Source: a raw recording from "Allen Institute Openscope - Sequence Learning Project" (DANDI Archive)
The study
Head-fixed mice on a running wheel passively watch three 2 s natural movie clips (A, B, C) while multi-plane two-photon imaging records four visual cortical areas at two depths each. Random-order sessions come before and after training with the fixed sequence A-B-C.

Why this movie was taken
It is one of many routine recordings, not chosen for its content, and may be uneventful. It is from a training session, repeats 374-384 of 500, 37 min in; one earlier training session is on record. Awake female mouse 688426 (Cux2-CreERT2;Camk2a-tTA;Ai93), lateromedial visual cortex (LM), 159 µm deep. GCaMP6f in upper-layer excitatory neurons brightens when a cell fires. Left: fluorescence, one fixed, wide contrast. Right: dF/F against each pixel's median in this clip, 0 to +64%, dim pixels damped; flickering speckle is noise. Pixels 1.21 µm; 142 frames, about 0.42 s apart, 0 to 59.32 s; each averages 4 raw frames, so fast events are blurred. Motion-corrected, cropped and smoothed. Clips run back to back: A at -1.2 s and about every 6 s after, B 2 s and C 4 s after each A. Running is fastest at about 15-24 s and 45-51 s (means 22-38 cm/s per 3 s), otherwise 0-7 cm/s.

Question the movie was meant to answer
Which cells, if any, change in fluorescence during the repeated sequence, and is any change related to a particular clip or to running?

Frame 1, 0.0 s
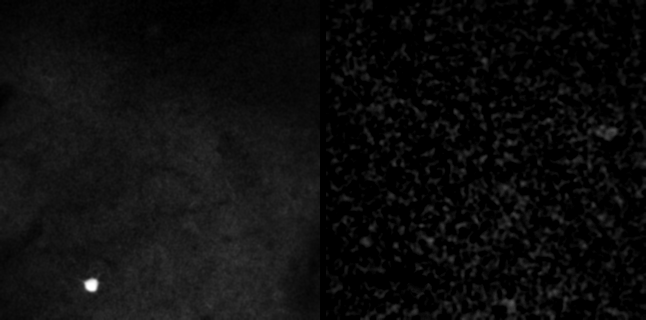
The system is the upper-layer excitatory network of LM, a higher visual area that receives much of its input from primary visual cortex. At 159 µm, the labelled Cux2-lineage neurons are probably layer 2/3 pyramidal cells, embedded in a neuropil of fine dendrites and axons. When one fires, calcium enters through voltage-gated channels and binds GCaMP6f, which brightens quickly and then dims; in visual cortex, its half-decay averaged 0.14 s in one transgenic line and 0.35 s after viral delivery (PMC4177405), so a brief burst can be mostly gone one or two frames later. Upper-layer visual neurons respond to natural movies in sparse, trial-variable episodes (PMC8397750), and locomotion can change their gain. The experiment asks whether particular cells follow clip A, B or C in this well-repeated sequence, or follow running instead.

Clip A has been playing for 1.2 s and the mouse is still or nearly so. The network looks quiet: the neuropil gives a dim, diffuse baseline crossed by darker strips, probably vessels, and few cell bodies stand out. One compact body is intensely bright yet shows no excess over its own median, so its brightness is not a transient now; it may overexpress the indicator, hold high calcium, or be autofluorescent. Only a small patch near the lateral edge of the field opposite it sits slightly above median, possibly a weakly active cell, but one frame cannot tie it to clip A.

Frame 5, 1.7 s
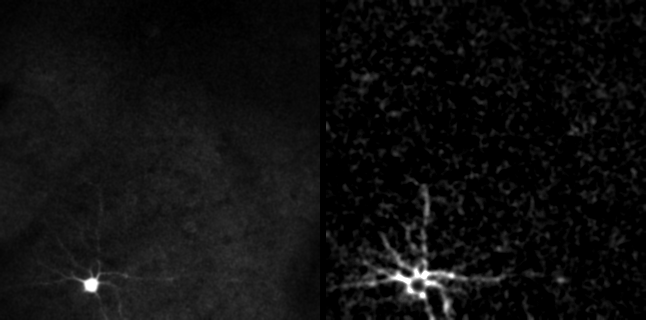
The intensely bright body is a living neuron that has just fired, probably a burst: calcium rises in its dendrites, which now light up as a radial arbor around the soma. Excess appears around the soma at 0.8 s, and by 1.3 s several branches are bright together; they strengthen further by 1.7 s. Back-propagating action potentials opening dendritic calcium channels would explain this near-synchronous rise, though synaptic input may contribute. This rules out simple autofluorescence, one of the earlier options. The soma's centre shows only about 8% dF/F, probably because its baseline is very high, with indicator or detector near saturation, so the thin dendrites report the activity better.

The rise begins about when clip B replaces A at 0.8 s and grows during B, with the mouse almost still, so running is an unlikely trigger. One coincidence cannot separate a B response from late A or spontaneous firing. A cell at the edge of the field just beneath the bright neuron fires one to two frames earlier: it is clearly raised at 0.4 s, late in A, and fading by 0.8 s. The weak patch seen at the start has faded, and no other cell rises comparably during B.

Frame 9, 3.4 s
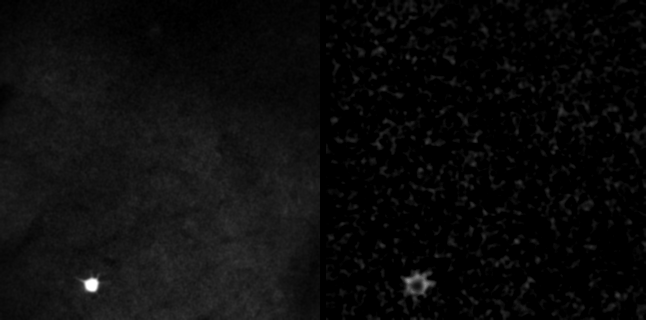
The neuron is clearing the calcium from its burst, and its outer dendrites recover before the region around the soma. The long branches lose nearly all their excess between 1.7 and 2.1 s, while the soma rim and dendrite stumps dim gradually and are still above baseline at 3.4 s. Thin dendrites have much membrane for little volume, so pumps and exchangers can clear them quickly; the bulkier soma, with more calcium and indicator to unload, probably lags. The outer loss is abrupt, and short branches look slightly stronger again at 2.5 s, so a small shift in focal depth or a few extra spikes may also contribute.

The decline starts while clip B is still playing, so firing was probably brief rather than sustained through B. Clip C's start at 2.8 s brings no new rise, and no other cell shows a lasting transient. Whether the neuron prefers B depends on later repeats.

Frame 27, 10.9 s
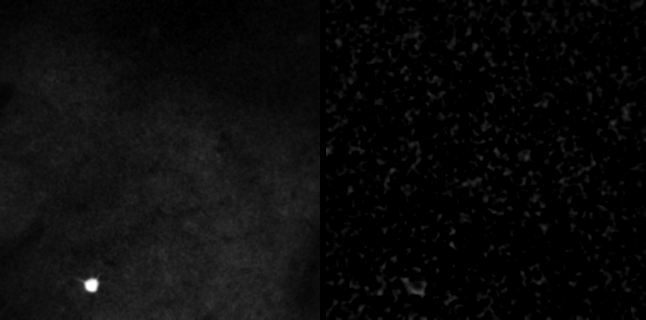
The bright neuron fires again, but not at the same point in the sequence, which weakens the idea that it prefers B. Its dendrites have lost nearly all their excess by 4.6 s, while its soma goes on dimming to a low at 7.2-7.6 s, in B, when a repeat of the first response would be building. The arbor is barely traceable at 8.8 s and relights by 9.3 s, about 0.4 s into C, then is almost cleared again at 10.9 s. Spontaneous bursting, or a loosely timed drive, fits better so far. The visible dimming of the soma also argues against its signal being fully saturated at rest, and it takes seconds, far longer than the dendrites need.

Other neurons take brief turns: one near the lateral edge opposite at 4.6 s (late C), one in mid-field through most of A (5.0-6.3 s), another mid-field at 6.7 s, two at 7.6-8.4 s (B), and a strong one at 8.8 s, just as C begins. Most of these compact, probably somatic signals fade within about a second, suggesting a few spikes each; in this mouse line single spikes often go undetected (PMC8060029). This is sparse, unsynchronised firing while the mouse barely moves, so running is an unlikely driver; clip preference needs repeats.

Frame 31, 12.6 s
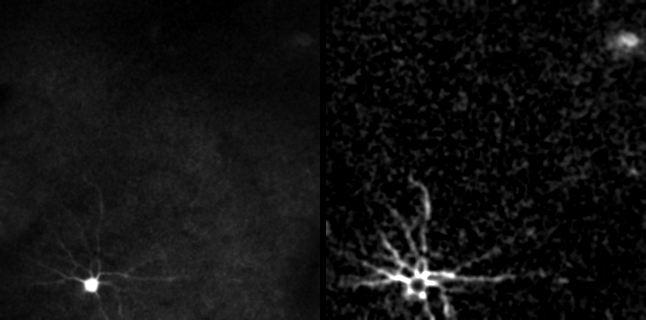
The bright neuron fires again, now late in clip A rather than in B or C. Its arbor is near baseline until 11.8 s; a faint excess rings the soma at 12.2 s, and by 12.6 s the branches light up far out, at least as strongly as in the first burst. Near-synchronous calcium entry after a burst would explain this. The faint rise begins before clip B starts at 12.8 s, so B is unlikely to have triggered it, and the three onsets so far fit no single clip.

A second cell, near the lateral edge opposite, brightens over the same two frames. Shared input, or arousal before the faster running from 15 s, could recruit both. The vessel-like strips and background texture stay in place and the neuropil brightens by only about a percent, so movement in depth is not needed to explain the two responses. A gradual decay in the next frames would further favour calcium.

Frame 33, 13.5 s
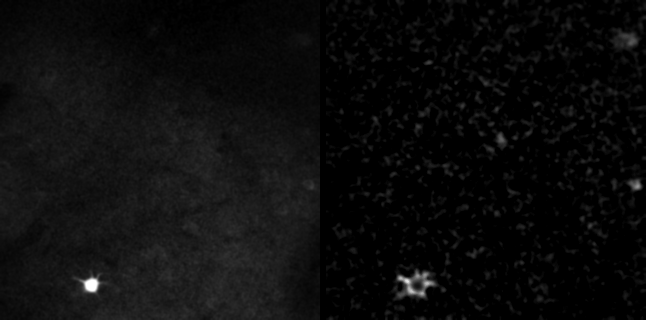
The bright neuron is clearing calcium again, and no renewed burst is seen as clip B plays (from 12.8 s). Its far branches lose most of their excess by 13.0 s, leaving the proximal dendrites and a fragment of one long branch; by 13.5 s only the soma rim and short stumps remain above median. This repeats the order after the first burst, as expected if thin dendrites extrude calcium faster than the bulkier soma.

The second cell, near the opposite edge, dims stepwise to a faint patch over the same 0.9 s, which fits GCaMP6f decay after a few spikes. That favours real firing in both cells, and the unchanged background texture gives no sign that a depth shift took the far branches away.

At 13.5 s another compact body near that edge and a fainter spot in mid-field rise above median, possibly weak firing early in B. One frame cannot establish either response, and the mouse is not yet in its faster run.

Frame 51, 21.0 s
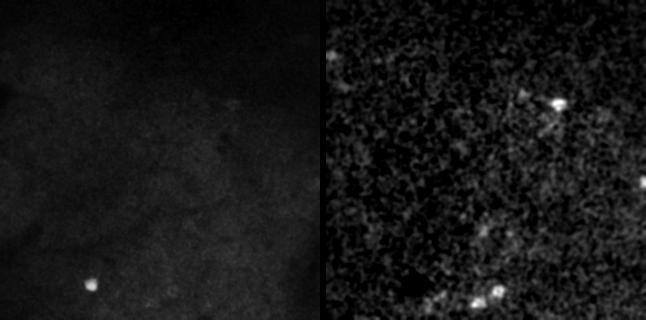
As the mouse runs, the bright neuron falls silent and other cells fire in turn. One cell on the field's dimmer side fires strongly at 15.1 s, 0.3 s into C, and decays by 16.0 s. A second cell there, barely raised at 16.0 s, fires in two bouts: early in A (17.2 s) and again, more strongly, from late A into B (18.5-18.9 s), nearly clearing by 19.8 s. A mid-field cell joins it more briefly at 17.2 s.

At 21.0 s, 0.2 s into C, several cells are lit together: a neighbour of the second cell with a faint process, probably a dendrite, one at the lateral edge, and an adjacent pair whose ring shape fits GCaMP excluded from the nucleus. The neighbour was already raised at 20.2 s, in B, so C did not start its firing. The neuropil also brightens by about 9% while its texture stays in place, consistent with shared axonal and dendritic input rather than refocusing. Running alone explains this poorly, since 19.8 s was quiet.

The bright neuron's dendrites show no excess from about 16 s, and its soma dims steadily, by about 30% to 21.0 s. Such slow clearing suggests heavy calcium buffering; running has not visibly driven it, and suppression or simply a pause in bursting could explain the silence.

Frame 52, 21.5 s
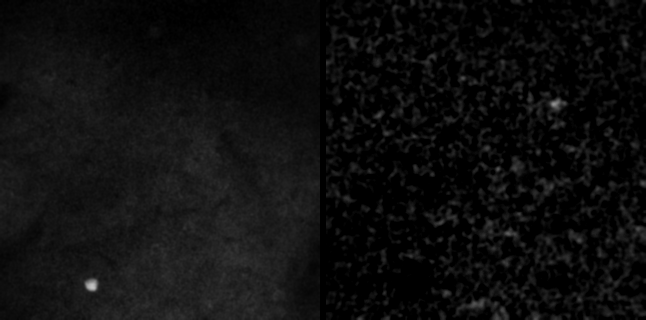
The co-activation at the start of clip C is over within one 0.42 s step, so it was a brief volley rather than sustained firing. The adjacent pair and the cell at the lateral edge lose most of their excess, while the diffuse neuropil signal falls with them to near its usual level. GCaMP6f can halve in 0.14-0.35 s (PMC4177405), so a few spikes shared by these cells and their inputs would fade this fast. Fast running could have moved the tissue in depth, but the vessel shadows and background texture keep their form through the rise and fall, which gives no sign of it.

The cell on the dimmer side that began to rise before C keeps a weaker somatic signal after its thin process has faded, as expected if it fired longer and residual calcium is still clearing.

Clip C is still playing, so no sustained C response is apparent in the cells that faded. The bright neuron's dendrites stay dark and its soma continues its slow decline, giving no sign that running is driving it.

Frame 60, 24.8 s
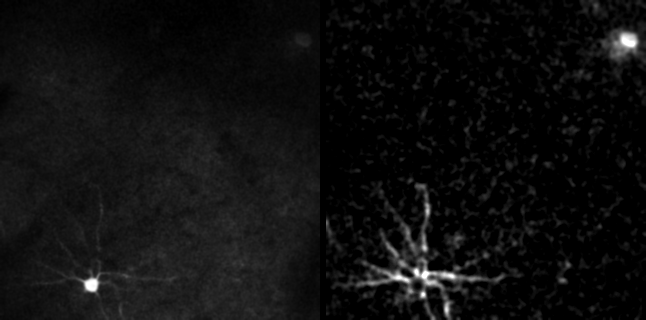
The bright neuron breaks its silence with another vigorous burst, just as the fast run ends. Its arbor is at or below median through 24.0 s, faintly traced at 24.4 s (late A), and bright to the far branches by 24.8 s, consistent with back-propagating spikes opening dendritic calcium channels. Its soma had dimmed by about 40% during the silence and regains nearly all of that within the same two frames. Neuropil elsewhere stays quiet, so refocusing is unlikely.

I should soften my earlier view that its onsets fit no clip: three of four now cluster near the A-to-B transition, though it skipped that point in the cycles between. Late A features or anticipation of B could drive it unreliably; chance remains possible. Bursting before and after the run, but not during it, also hints at suppression by running.

The second cell that joined at 12.6 s, near the opposite lateral edge, brightens again in the same two frames, suggesting shared input or arousal. Earlier in A, the dimmer-side cell weakly rekindles at 23.1 s, then a neighbour fires at 23.6-24.0 s and has largely cleared by 24.4 s.

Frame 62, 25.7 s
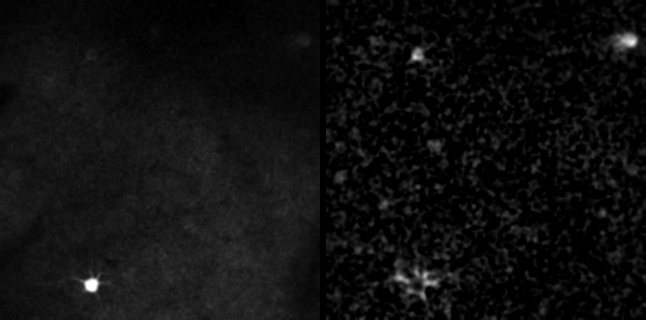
The bright neuron has stopped bursting and is clearing calcium through early clip B, so this response, like the earlier two at the A-to-B transition, is brief rather than sustained by B. Its far branches weaken to traces at 25.2 s and are lost by 25.7 s, leaving only proximal dendrites above median. That graded outside-in loss, now repeated, favours faster calcium removal from thin dendrites, though a small depth shift could also hide distal branches.

The co-active cell near the opposite edge dims more slowly: its halo fades by 25.2 s, but its compact core, probably the soma, stays well above median at 25.7 s. This suggests a larger calcium load or a few further spikes, and makes real firing more likely than momentary refocusing.

At 25.7 s, 0.9 s into B, another compact body on the dimmer side brightens, probably a neuron starting to fire. With one frame, neither a B response nor movement into focus can be excluded.

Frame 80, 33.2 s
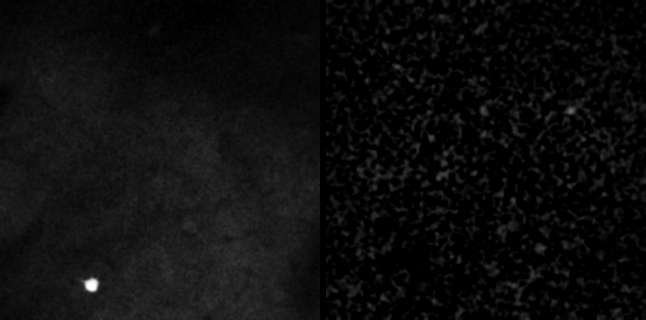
The bright neuron fires twice more, once off its usual timing and once on it, so its link to the A-to-B transition stays loose. Its arbor clears by 27.3 s, then relights weakly along its proximal and some longer branches at 28.6-29.0 s, spanning late C and the start of A, while the soma regains its lost signal: a smaller burst. That has faded by 29.9 s. By 30.7 s, just before clip B, the arbor is lit far along several branches while neuropil elsewhere stays quiet. Four of six onsets now fall near this transition, so late A features or anticipation of B may drive it, though it skipped some cycles. The dendrites stay raised to 31.6 s; only the soma rim remains at 32.0 s and almost nothing at 33.2 s, so the response does not last through B.

The co-active cell near the opposite edge dims until about 29.4 s, slowly enough to suggest continued sparse spiking, but does not join the new bursts, weakening the partner idea.

Other cells take brief turns: two rise in late B (26.5 s), before C begins, a mid-field ring in C (27.8 s), others in mid-to-late C (28.2 and 28.6 s), and one alongside the 30.7 s burst. With the mouse nearly still, running is not needed for any of this.

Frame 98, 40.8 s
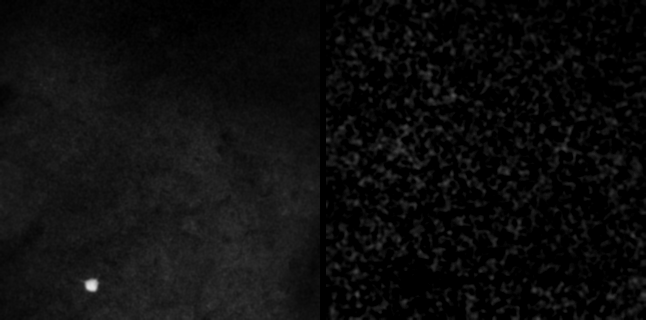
The bright neuron stays silent through a whole cycle, including the A-to-B transition, so its link to that point is unreliable at best. No arbor lights up at 37.0 s, 0.2 s into B, or at 38.3 s, when residual calcium from a burst should still show. Its soma instead dims slowly to a low at 38.7 s, probably as calcium clears, then partly recovers by 40.0 s without any lit dendrites; a little sparse firing or a slight focus change could do that. Because the mouse is nearly still, this pause weakens my suggestion that running suppresses it.

Other neurons fire briefly. A cell near the opposite lateral edge brightens at 36.6-37.0 s and has cleared by 38.3 s; it lies well away from the one co-active at 12.6 and 24.8 s, which stays quiet here. The mid-field ring that fired in C in an earlier cycle is weakly raised late in A (36.6 s), then responds strongly 0.3 s into C (39.1 s), its ring fitting nuclear exclusion of GCaMP, and is gone by 40.8 s. A patch at the other edge is weakly raised during C in two successive cycles (34.5 and 39.1 s), but it rose more strongly in B at 7.6 s, so a C preference is doubtful.

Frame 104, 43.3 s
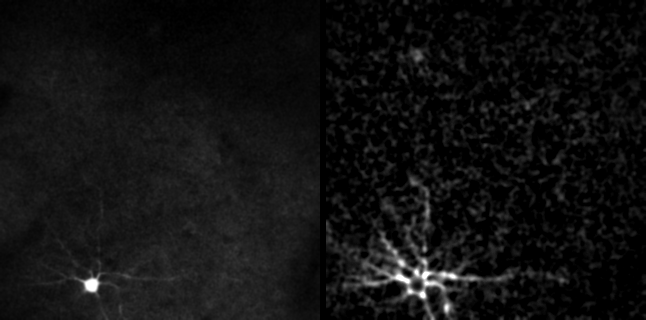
The bright neuron ends its pause with another vigorous burst at the A-to-B transition, so its preferred moment looks more consistent than the last silent cycle suggested. Its arbor stays at or below median through clip A to 42.5 s. By 42.9 s, as B begins, several long branches are lit together, and by 43.3 s they are much stronger, with thick proximal dendrites and bends far from the soma resolved. Back-propagating spikes opening dendritic calcium channels remain the likeliest cause. The soma also brightens, while neuropil elsewhere barely changes, which argues against refocusing.

Five of seven onsets now fall near this transition, in five of eight cycles: the timing is biased but the response often fails. Late A features, the scene change or anticipation of B could all drive it. The mouse is not yet running fast, so running is not needed.

Two other small patches rise weakly, one mid-field at 42.9 s and another on the dimmer side at 43.3 s, probably sparse firing; neither accompanies the burst through both frames.

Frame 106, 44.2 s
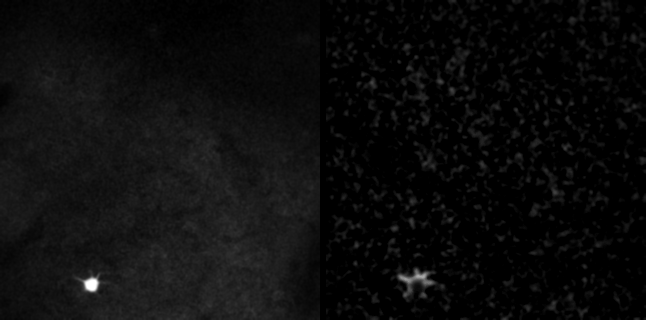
The bright neuron has stopped bursting and is clearing its calcium while clip B is still playing, so even this vigorous response is a brief event at the A-to-B transition rather than a sustained B response. Its far branches shrink to traces by 43.8 s, while the thick proximal dendrites stay strongly raised. By 44.2 s, 1.4 s into B, only short stumps and a dimmer soma rim remain.

Pumps and exchangers probably empty the thin dendrites fastest. I should soften my earlier use of this outside-in order as evidence, however: the far branches start with less excess, so even a uniform decay would sink them into the noise first. The neuropil shows no matching change, so refocusing is probably minor.

The cell on the dimmer side that rose at 43.3 s is still raised at 43.8 s and gone by 44.2 s. Lasting two frames makes a few real spikes more credible than noise.

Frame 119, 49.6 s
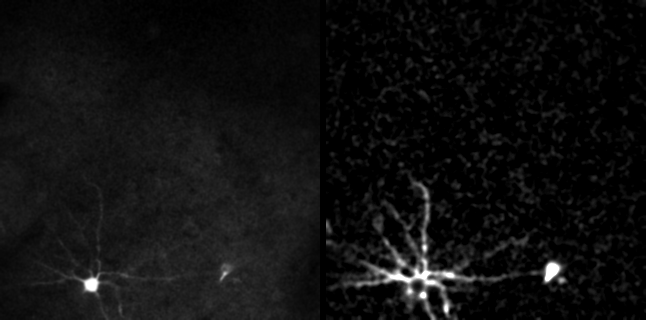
The bright neuron bursts again at the A-to-B transition, this time while the mouse is running fast, so my suggestion that running suppresses it now looks wrong. Its dendrites lose the last excess by 45.9 s (C) and rest at or below median through 48.8 s. A first faint trace of the arbor appears at 49.2 s, 0.3 s into B, as the soma starts to brighten, and by 49.6 s calcium fills many dendrites, some to far, curved ends, consistent with vigorous back-propagating spikes. Neuropil elsewhere barely changes, arguing against refocusing.

Six of eight onsets now fall near this transition, in six of nine cycles. With no visible rise at 48.8 s, the scene change or early B features explain this onset more easily than late A.

A second cell, toward the opposite edge and moderately raised during A (47.1-48.0 s), also brightens strongly at 49.6 s. Shared drive is plausible; a branch reaching toward it does not prove a connection. Earlier, one cell fires strongly in late C (46.7 s). The mid-field ring that responded early in C one cycle before fires 0.3 s into A instead and has almost cleared by 48.0 s, which weakens its link to C. Two edge cells are weakly raised at 48.8 s.

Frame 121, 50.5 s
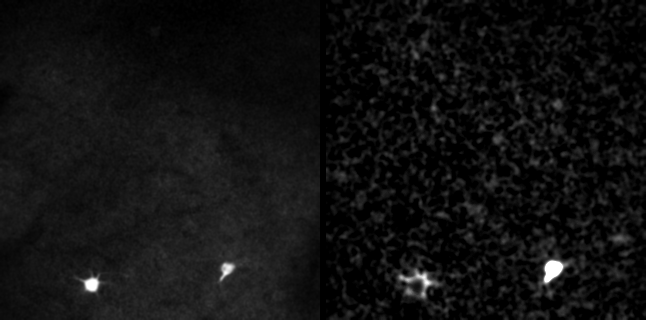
The two co-active neurons now part ways: the bright neuron clears its calcium during clip B, while its companion keeps gaining signal. The bright neuron's far branches break into weak traces by 50.1 s, and only short proximal stumps and a dimmer soma rim stay raised at 50.5 s, 1.6 s into B. Even with the mouse running fast, its response is therefore brief, like the earlier ones.

The companion's soma fills out and brightens through both steps, its raw signal roughly doubling from 49.6 to 50.5 s, and its stout tapering process stays lit. GCaMP6f should be fading by now after a single brief burst, so continued spiking is the likeliest cause. Away from this cell and its glow the background texture does not change beyond its usual frame-to-frame variation, so a shift in depth during running is a less likely cause of either the companion's rise or the loss of the other cell's branches. Shared input might have started both responses, but it does not explain their different durations. One cycle cannot show whether B, running or both sustain the companion.

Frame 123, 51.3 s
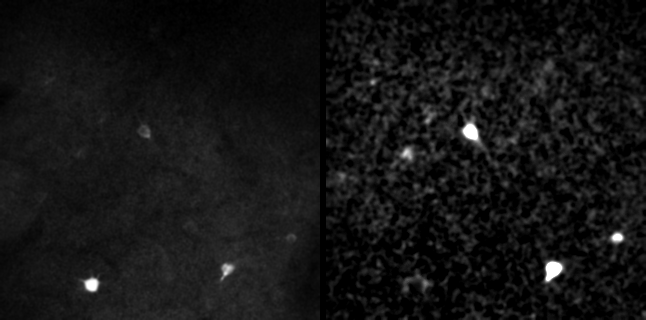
As clip C begins, a different set of neurons fires. At 50.9 s, as C starts, these cells show little; by 51.3 s a mid-field cell and a smaller one near the companion's edge of the field are both strongly raised, and another mid-field patch rises more weakly. The larger mid-field cell appears as a ring, fitting GCaMP kept out of the nucleus, and sends out a thin process, probably a dendrite filled with calcium by its spikes.

This mid-field ring also fired in C at 27.8 and 39.1 s, without running, but it fired just as clearly early in A at 47.1 s, one clip cycle earlier, so it is biased toward C at most. Neuropil brightens by about 8% across the field, nearly matching the rise as C began at 21.0 s during the first run, while its texture stays close to its usual form. Shared visual input that is stronger during running would explain both; C starts with the mouse still brought no such rise.

The companion stays far above median, but its raw signal is lower than at 50.5 s, so its spiking has probably slowed. The bright neuron is nearly cleared, and C does not re-excite it.

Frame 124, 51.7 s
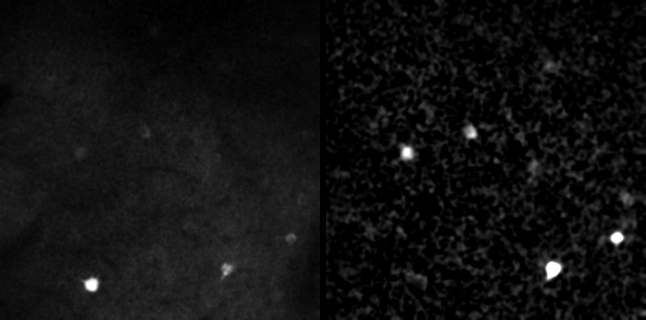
Activity during clip C passes from one mid-field neuron to another, so these cells share the clip but peak at different moments within it. The ring-shaped cell that fired by 51.3 s keeps a weaker somatic signal at 51.7 s, 0.8 s into C, and its dendrite has sunk into the noise, as expected for GCaMP6f after a brief burst. The nearby weaker patch has meanwhile become a bright, compact soma, which suggests it spiked later or added spikes. Different features within C could drive the two in turn. Neuropil around them also dims, as it should if the brief shared input is over; its texture gives no sign of a shift in depth that could favour one soma over the other.

The smaller cell near the companion's edge stays strongly raised, probably through continued spiking. The companion is still far above median, but its soma and process are dimming in raw signal, so it is clearing calcium. The bright neuron has only a faint proximal trace left, and C still does not re-excite it.

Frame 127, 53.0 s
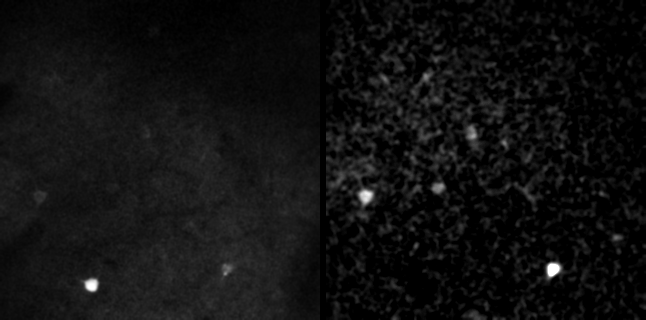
As clip C ends, the neurons that fired during it fall quiet and another takes over. The cell near the companion's edge of the field dims stepwise from 52.2 s to a trace at 53.0 s, as GCaMP6f should after spiking stops. The companion also clears slowly, its process and raw somatic signal fading but its core still well above median, so its activity outlasts B without restarting in C.

The two mid-field cells lose nearly all their excess by 52.2 s, showing that both fired only briefly, early in C. One, the ring-shaped cell, is weakly raised again at 53.0 s, probably from a few spikes.

A neuron at the opposite lateral edge brightens by 52.6 s and stays strong at 53.0 s, suggesting several spikes. Its onset precedes clip A (52.9 s), so A did not trigger it. A weaker mid-field soma and a thin, probably dendritic branch appear only at 53.0 s, too early to assign to A. The bright neuron remains silent.

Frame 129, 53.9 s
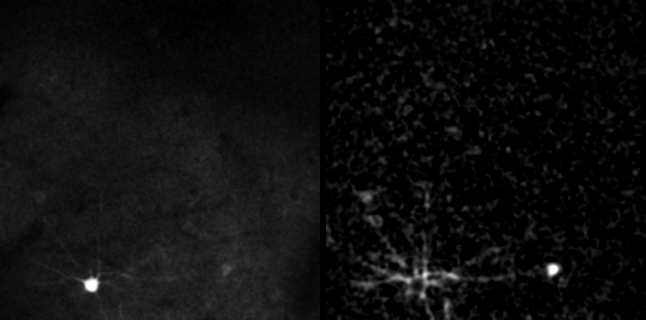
The bright neuron bursts again, but halfway through clip A rather than at the A-to-B transition, so I should loosen that link. Its arbor is at or below median at 53.4 s and lit far along many branches at 53.9 s, 1.0 s into A and 1.0 s before B. Calcium probably entered with back-propagating spikes. The scene change to B cannot have caused this burst; an A feature, a loosely timed drive or spontaneous firing could. The mouse has slowed and neuropil elsewhere does not rise, so neither running nor refocusing is a likely cause.

The companion keeps dimming in raw signal and does not join this burst, so the two cells need not share their drive. The lateral-edge neuron stays strong at 53.4 s, then falls to a weak trace, as expected once spiking stops, while a ring-shaped neighbour rises weakly. The mid-field soma and branch vanish by 53.4 s as the diffuse neuropil signal subsides; brief firing explains this, and the steady background texture does not point to a shift in depth.

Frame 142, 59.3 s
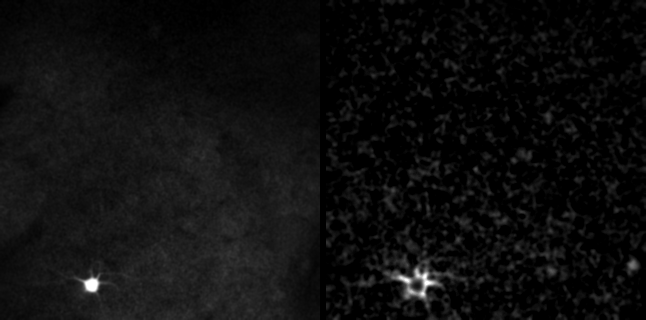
The bright neuron enters its most active spell, firing repeatedly at scattered points of the sequence. The burst that began in mid-A peaks at 54.3 s, still in A, among its strongest. Proximal dendrites then stay raised through 55.1-55.5 s, into B, longer than after earlier bursts, so spikes were probably added as A gave way to B. They are fading by 56.4 s when the arbor rekindles at 56.8 s, as B gives way to C. It clears to a faint soma rim by 58.5 s, then lights up again along long branches at 58.9 s, just as A begins, and its proximal dendrites are still bright at 59.3 s. Neuropil elsewhere stays within its usual range, so refocusing is unlikely. Only six of eleven onsets sit near the A-to-B transition, a bias that random timing could produce. The mouse is slow or still, so running does not explain this spell.

The companion brightens again at 55.5 s, peaks near 56.0 s and fades through C, so it probably resumed spiking during B without running. A B preference remains tentative, because it also rose in A at 47.5 s. Three other cells fire briefly: one late in A (54.3-54.7 s), a mid-field one as B begins (55.1 s) and one early in C (57.2-57.6 s), in keeping with sparse activity.

